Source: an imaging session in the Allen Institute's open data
# Strong gratings mute the movement signal of VIP interneurons, except in a few deeper cells

Twice in this hour of recording the mouse had a long restless spell on its wheel. The first time, about two minutes in, the screen showed mostly faint patterns, and VIP interneurons throughout the upper visual cortex became intensely active. The second time, around minute twenty, the mouse moved about as fast, but the screen showed only high-contrast patterns. Most of the same cells hardly responded. A handful, nearly all about 250 µm deep or more, carried on as before.

VIP cells are often described as the route by which visual cortex learns that the animal is moving. In this mouse that route was open mainly when there was little to see.

## The circuit and the experiment

VIP cells are inhibitory neurons named for the vasoactive intestinal peptide they make. Other work shows that they chiefly inhibit somatostatin (SST) interneurons, which inhibit pyramidal cells, so VIP activity tends to release the cortex from inhibition. SST cells inhibit VIP cells in return. Locomotion recruits VIP cells, whereas large, high-contrast patterns recruit SST cells (Dipoppa et al., 2018, Neuron; Millman et al., 2020, eLife). Only the VIP side of this contest was recorded here, so every statement below about SST or pyramidal cells is an inference.

A head-fixed female mouse, 132 days old, carried the calcium indicator GCaMP6f in her VIP cells. Eight stacked planes of primary visual cortex, each 400 µm wide, were imaged about 9.5 times a second for 63 minutes. Seven planes, from 80 to 300 µm deep, gave usable signals. They held 92 active cells, counting once any cell that appeared in several planes and leaving out dim or silent ones.

The mouse had no task. She watched gratings drift in eight directions, each for 2 s, with 1 s of grey between them. Two blocks mixed contrasts from 5% to 80% at a drift rate of 1 Hz. Two others held contrast at 80% and varied the rate from 1 to 15 Hz. On 27 of the 1,120 trials the grating was left out, and six minutes of grey screen divided the session in half. Below, "faint" means 5–20% contrast and "strong" means 40–80%.

This mouse shuffled and rocked but seldom ran: she went forward faster than 5 cm/s for only about 1% of the time. "Moving" means that the wheel averaged more than 1 cm/s in either direction, which happened on 137 trials, typically at 2 cm/s. She was still, below 0.2 cm/s, on 796. No pupil or eye measurements were available, so movement here cannot be separated from the arousal that accompanies it. Activity is given as ΔF/F, the percentage by which a cell's fluorescence exceeds its baseline, and differences are in percentage points. A large constant background in the images probably shrinks all these percentages.

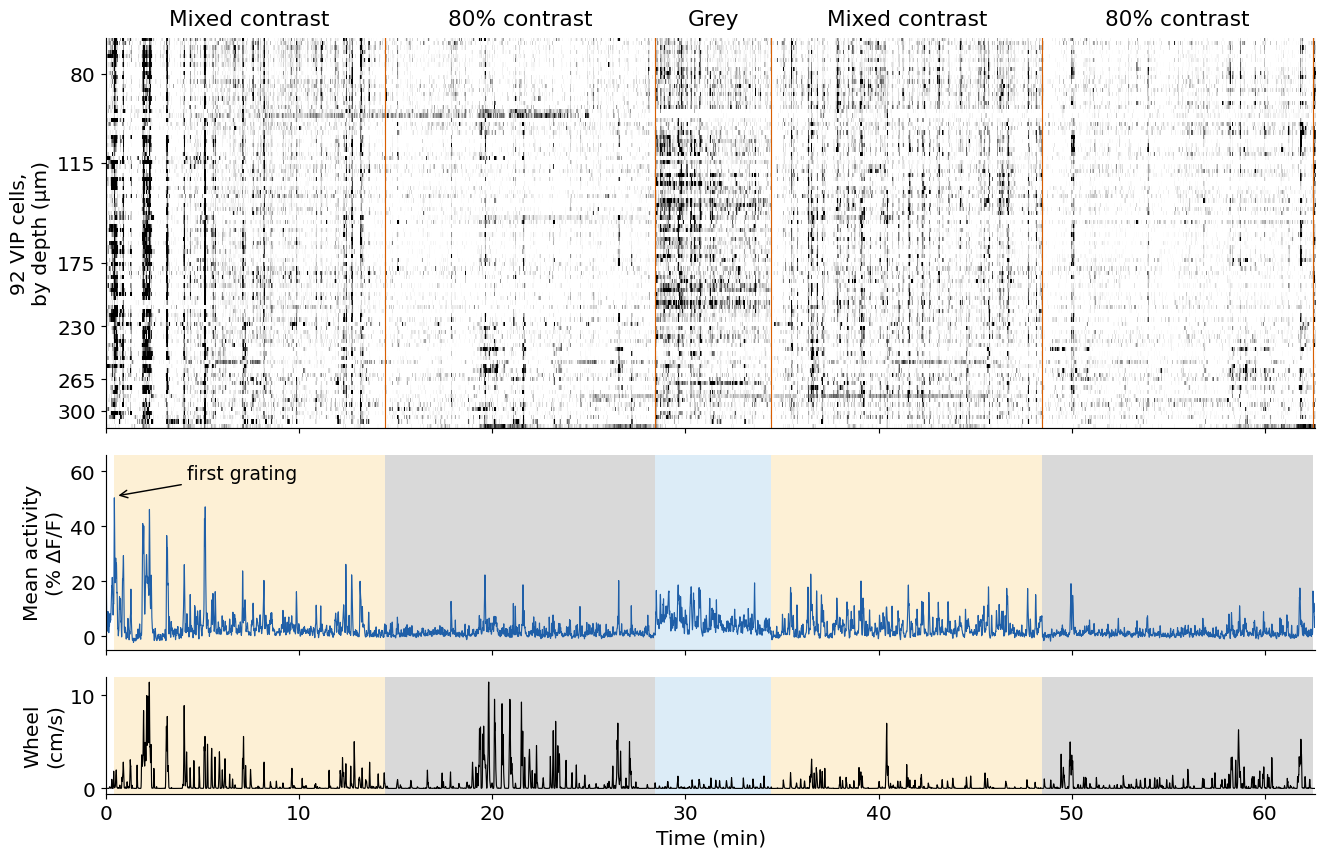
The whole session is shown above, one row per cell, with darker marks for more activity. The population is lively under mixed contrasts and on the grey screen, and nearly silent through both 80% blocks. The two restless spells appear in the wheel trace at the bottom.

## 1. Contrast turns nearly every active VIP cell down

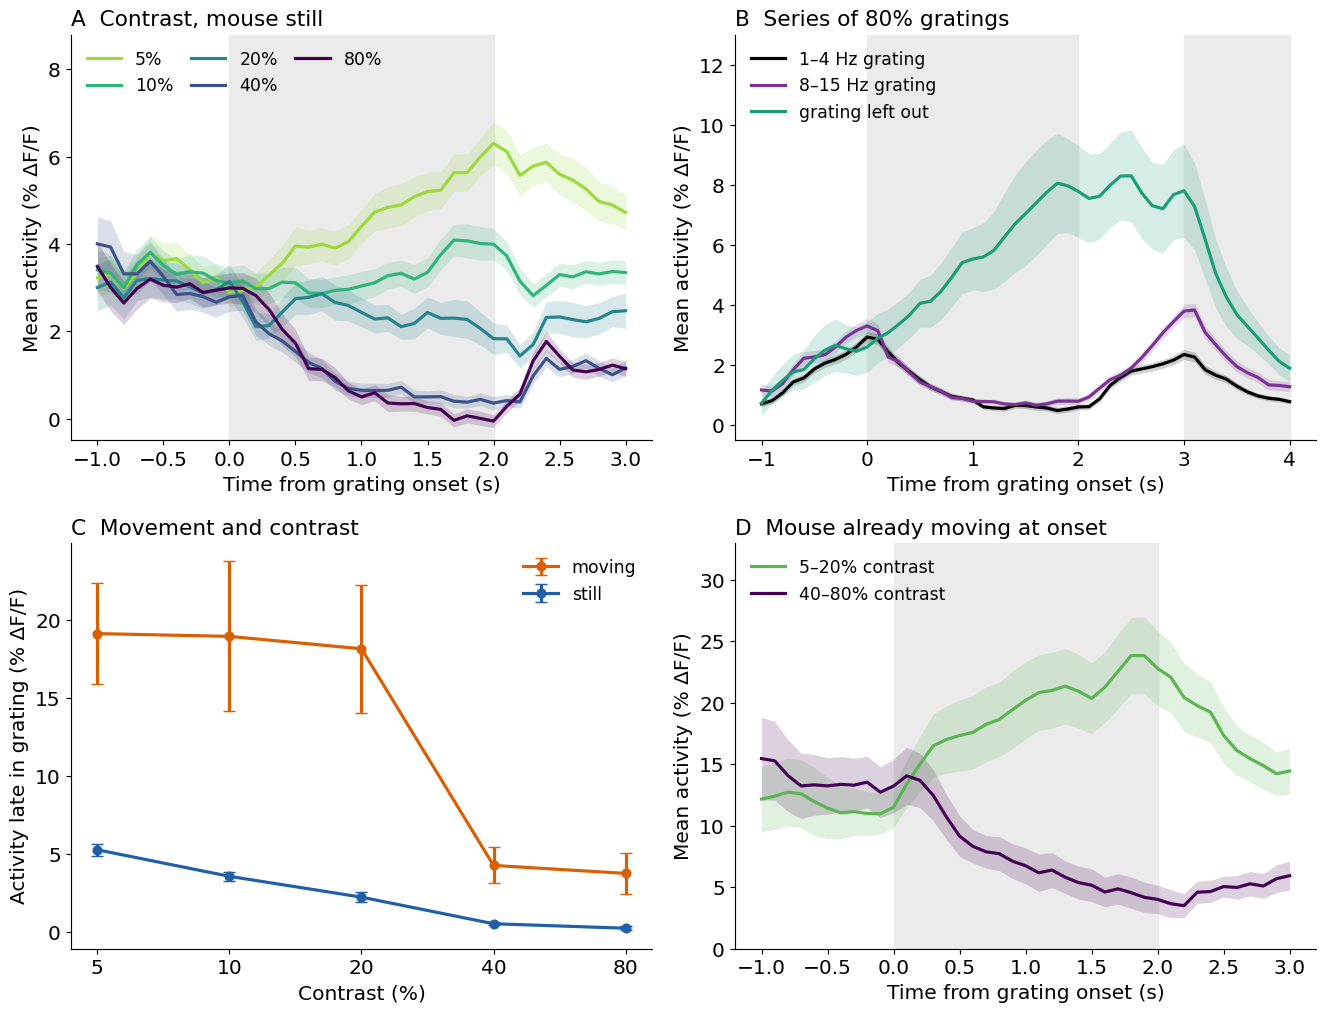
With the mouse still, mean activity in the last second of a grating fell steadily with contrast: 5.3% ΔF/F at 5% contrast, then 3.6, 2.2, 0.5 and finally 0.2 at 80% (panel A; bands and bars are standard errors). Activity declined significantly with contrast in 89 of the 92 cells and rose in none. When all the glow of the surrounding tissue was subtracted, 76 cells still showed the decline.

Suppression began 0.1–0.2 s after a strong grating appeared, and fluorescence then decayed with a time constant of about 0.4 s. The indicator itself decays slowly, so firing probably stopped faster than that.

This much is expected. Millman and colleagues found that VIP cells prefer low contrast and SST cells high contrast, which makes inhibition from SST cells the likely cause. In the still mouse, only the faintest grating added anything to an empty screen. It beat the blank trials (5.3 against 3.4, p = 0.03), whereas 10% contrast matched them and 20% already fell below. Across all trials its advantage disappeared, but only because the mouse happened to move on a larger share of the blanks. The preference for faint gratings thus seems to be partly a modest excitation and partly the absence of suppression.

## 2. The screen sets how much movement can add

Under faint gratings, movement raised mean activity from 3.7 to 18.6% ΔF/F, and 86 of the 92 cells followed the wheel significantly. Under strong gratings shuffled into the same blocks, movement raised it only from 0.4 to 4.0. A moving mouse facing a strong grating therefore had about as much VIP activity as a still mouse facing a faint one.

The transition was steep. In the moving mouse, activity held at 18–19% for contrasts of 5, 10 and 20%, then fell to about 4% at 40% contrast (panel C, with only 6–19 moving trials per point). In the still mouse, 20% contrast had already halved activity. Movement may let VIP cells withstand moderate contrast until, somewhere between 20% and 40%, they give way.

The clearest cases are trials on which the mouse was already moving when the grating appeared (panel D). A faint grating let activity climb from 11 to 22%. A strong one drove it down from 13 to 5%. The mouse also tended to slow on those trials, but activity fell just as steeply, from 6.5 to 2.6%, on 27 strong-grating trials across the session in which she kept up her speed.

Timing within the session is a serious rival explanation, because 21 of the 30 moving trials with faint gratings fell in the first six minutes or so, when the cells were at their most responsive. The effect shrank afterwards but remained: movement added 7.6 points under faint gratings and 2.3 under strong ones. Among 20 pairs of moving trials matched for speed and lying within 90 s of each other, the faint grating gave more activity in 18 (14.8 against 4.3% on average).

Contrast did not abolish the influence of movement. Calcium events, a rough stand-in for firing, increased about sixfold with movement under both faint and strong gratings. They simply started about seven times lower under strong ones. Movement and contrast thus combined roughly by multiplication. Mutual inhibition could produce this: once SST cells have the upper hand, the same movement-related input would yield few VIP spikes. Millman and colleagues likewise found that running enhanced VIP responses at low contrast, and Dipoppa and colleagues that it boosted responses to small gratings but not to large ones. Here the effect appeared during movements far short of running.

## 3. A few deeper cells keep reporting movement

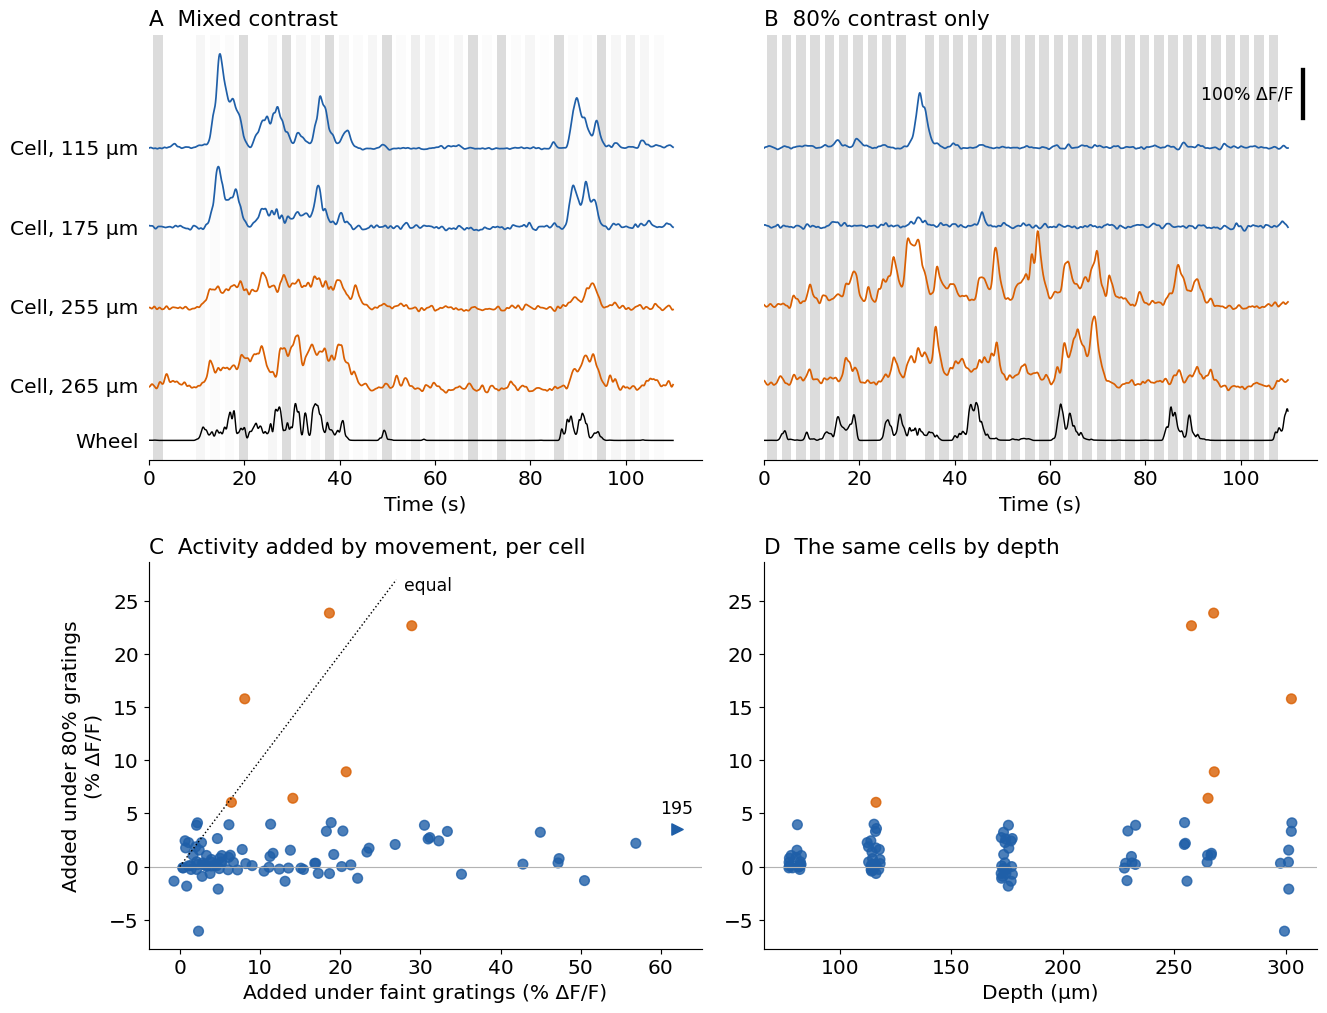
Panels A and B show four cells during the two restless spells, with darker stripes for stronger gratings. Under mixed contrasts all four follow the wheel. Under 80% gratings the two upper cells fall almost silent. The one large burst in the top cell comes just where a grating was left out. The two deeper cells stay active, although they trail the wheel by about 2 s and some of their largest bursts come in its pauses. They may follow arousal more than movement itself.

Six of the 92 cells, shown in orange, gained more than 5 points from movement during the 80% blocks. They gained 14.0 points on average, close to their 16.2 under faint gratings. The other 86 cells gained a similar 14.8 points under faint gratings, but only 0.8 in the 80% blocks (panel C). The difference held on trials that played no part in choosing the six: under strong gratings in the mixed blocks, they gained 14.7 points and the rest 2.8.

Resistance was fairly stable. Across all cells, the size of the movement signal in the first 80% block predicted its size in the second, about half an hour later (rank correlation 0.62). The two most resistant cells gained 21–26 points in both blocks, though three of the other four weakened. Displacement of the brain is an unlikely cause. Each of the five deep cells also brightened in a neighbouring plane, and the gap between the groups survived full subtraction of the surrounding glow.

Five of the six lay among the 20 cells at 255–300 µm, and only one among the 72 cells above (panel D). Most deep cells were nevertheless ordinary, and the overall trend with depth was weak (rank correlation about 0.2). Three of the five, including the two strongest, sat within about 130 µm of one another sideways and rose and fell together (correlations 0.55–0.69), so they may be one local group. The 5-point line was drawn after seeing the data, and these cells could also be the tail of a continuum. Their position does agree with Dipoppa and colleagues' report that locomotion boosts VIP visual responses more at greater depth.

The resistant cells still felt the gratings: five of the six dipped significantly when one appeared, most reliably when the mouse was still. Either weaker inhibition or stronger movement-related drive could let them escape when she stirs. Inhibitory subtypes are known to differ in how strongly they follow behavioural state (Bugeon et al., 2022, Nature). That these cells are a distinct molecular subtype is a guess.

## 4. The cells recover whenever the screen empties

During the 80% blocks, VIP cells were active in the gaps. They began to recover about 0.2 s after each grating ended, and rose from about 0.6 to 3% ΔF/F before the next one cut them off. Seventy-seven cells showed this rise.

The rise could be mistaken for anticipation of the next grating. But on the 15 occasions in these blocks when the grating was left out, activity did not peak at the expected moment. It climbed for about two more seconds, to nearly 8% on average (second figure, panel B). The height depended on the mouse: about 4% on the ten still trials and 16% on the four moving ones. Similar ramps occur in trained mice when a familiar image is omitted (Garrett et al., 2020, eLife). Here they needed no task, and slow release from inhibition could explain them, although expectation is not excluded.

Recovery depended on what had just been shown. All drift rates suppressed the cells to about 1% or less. Yet in the still mouse the rebound was twice as large after 8–15 Hz gratings as after 1–4 Hz gratings (2.2 against 1.1 points), and the difference appeared in both blocks. One guess is that slow gratings drive SST cells better and leave longer-lasting inhibition behind.

When the gratings stopped for six minutes, mean activity rose to 5.3%, from 1.4% in the preceding six minutes, although the mouse moved less. Eighty cells became more active. The population produced some 38 shared bursts, each lasting about 1.7 s, and its mean activity sank from 7.6% in the first minute to 3.5% in the last. That decline could be a fading rebound from prolonged suppression, or a mouse growing drowsy.

## 5. Faint gratings reveal private direction preferences

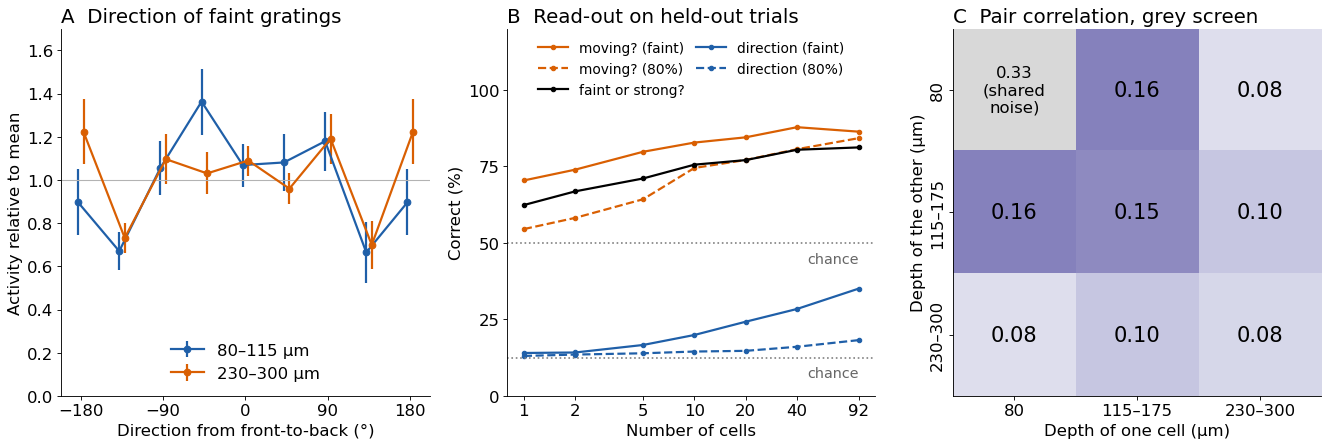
Millman and colleagues reported that virtually all VIP cells respond to faint gratings moving roughly from front to back, the way the world flows past a running mouse. This mouse showed only a weak version of that bias. Front-to-back and back-to-front gratings gave similar mean activity, 6.3 and 5.8% ΔF/F, taking the direction convention to be the same as in that study.

A broad tilt towards the front-to-back half of the directions emerged once movement and preceding activity were allowed for (panel A). Its amplitude was 14% of mean activity (p = 0.01). It reached 21% in cells at 80–115 µm and was only 7%, not significant, at 230–300 µm. Most of it came from the two oblique back-to-front directions, which gave about 30% less activity than average. The scarcity of real running may be one reason the bias was so small, since it was also weak in Millman's mice when they stood still.

Individual cells were more particular than their average. Beneath the fluctuations they shared, 25 cells had a significant direction preference for faint gratings, and their preferences covered all eight directions. At 80% contrast no cell passed the same test.

The pattern across all 92 cells identified a faint grating's direction on about 36% of held-out trials, where chance is 12.5% (panel B). Ten cells managed about 18% and forty about 26%. The population average alone gave 14%, so the information lay in which cells were active. Still trials alone gave 30%, which rules out wheel movement as the source, though not eye movement. At 80% contrast, accuracy was only about 17% despite twice as many trials.

Coarser facts took far fewer cells. Under faint gratings, five randomly chosen cells told a moving mouse from a still one with 80% accuracy, and all 92 reached about 88%. Under 80% gratings the same 80% accuracy took about forty cells, as expected if the signal survives strongly in only a few. Ten cells told faint from strong gratings on 75% of trials, against 81% for the whole population.

VIP cells thus seem to carry a common signal about state and contrast, with a smaller private signal about direction on top. The private part plausibly comes from each cell's own sample of tuned excitatory inputs, and is largely hidden when strong gratings silence the cell.

## 6. Shared fluctuations fade slowly with distance

On the grey screen, the average pair of cells had a correlation of 0.12 after full subtraction of the surrounding glow. Sideways distance mattered modestly: the correlation was 0.16 for cells 25–75 µm apart and still 0.11 beyond 250 µm. It fell to 0.07 for cells separated by 140 µm or more in depth.

The cells nevertheless showed little sign of forming layers (panel C). Those at 115–175 µm correlated as well with cells at 80 µm as with each other, at about 0.15. Deep cells, whose signals were noisier, reached only 0.08–0.10 with partners at any depth, including their own. Pairs within the 80 µm plane reached 0.33, but that plane alone carried strong shared imaging noise. In the other planes, allowing for each cell's overall tendency to correlate, the correlation fell by roughly 0.02 per 100 µm both sideways and in depth.

A widely broadcast input, with a little local excitation shared between neighbours, could produce this pattern. The recording does not identify either source.

## 7. The first grating broke the rule

The largest population event of the hour was the response to the very first grating. At 40% contrast, it should have suppressed the cells, as the other 110 gratings of that contrast did by 2.1 points on average. Instead mean activity jumped by 38 points, peaking 0.7 s after onset, and 74 of the 92 cells took part. None of the other 764 strong gratings produced a rise above about 9 points. The mouse had shuffled just beforehand, and activity was already near 20% and climbing, but she barely moved during the grating.

The next strong grating, nine seconds later, was already suppressive. Six minutes of grey did not restore the response either: the first grating after that pause, at 80% contrast, produced no rise.

This is a single trial and can only be suggestive. Garrett and colleagues found that novel images drive VIP cells while familiar ones suppress them. A surge of neuromodulatory or top-down input at the start of stimulation may have briefly overpowered the inhibition. Startle would look the same, and the cells also reached about 30% in the first second of imaging, before any grating had appeared.

## What this suggests about the circuit

In this one mouse, most VIP cells were most active when the animal was stirring and the visual input was weak or absent. Strong gratings cut that activity within a fraction of a second, and it took seconds to return. If these cells disinhibit pyramidal neurons as other work indicates, they would raise cortical gain when an alert animal has little to see, and withdraw once the image is strong. A few deeper cells would keep delivering news of movement or arousal even under strong gratings. Whether they contact different targets from their neighbours is the main question this session leaves open.

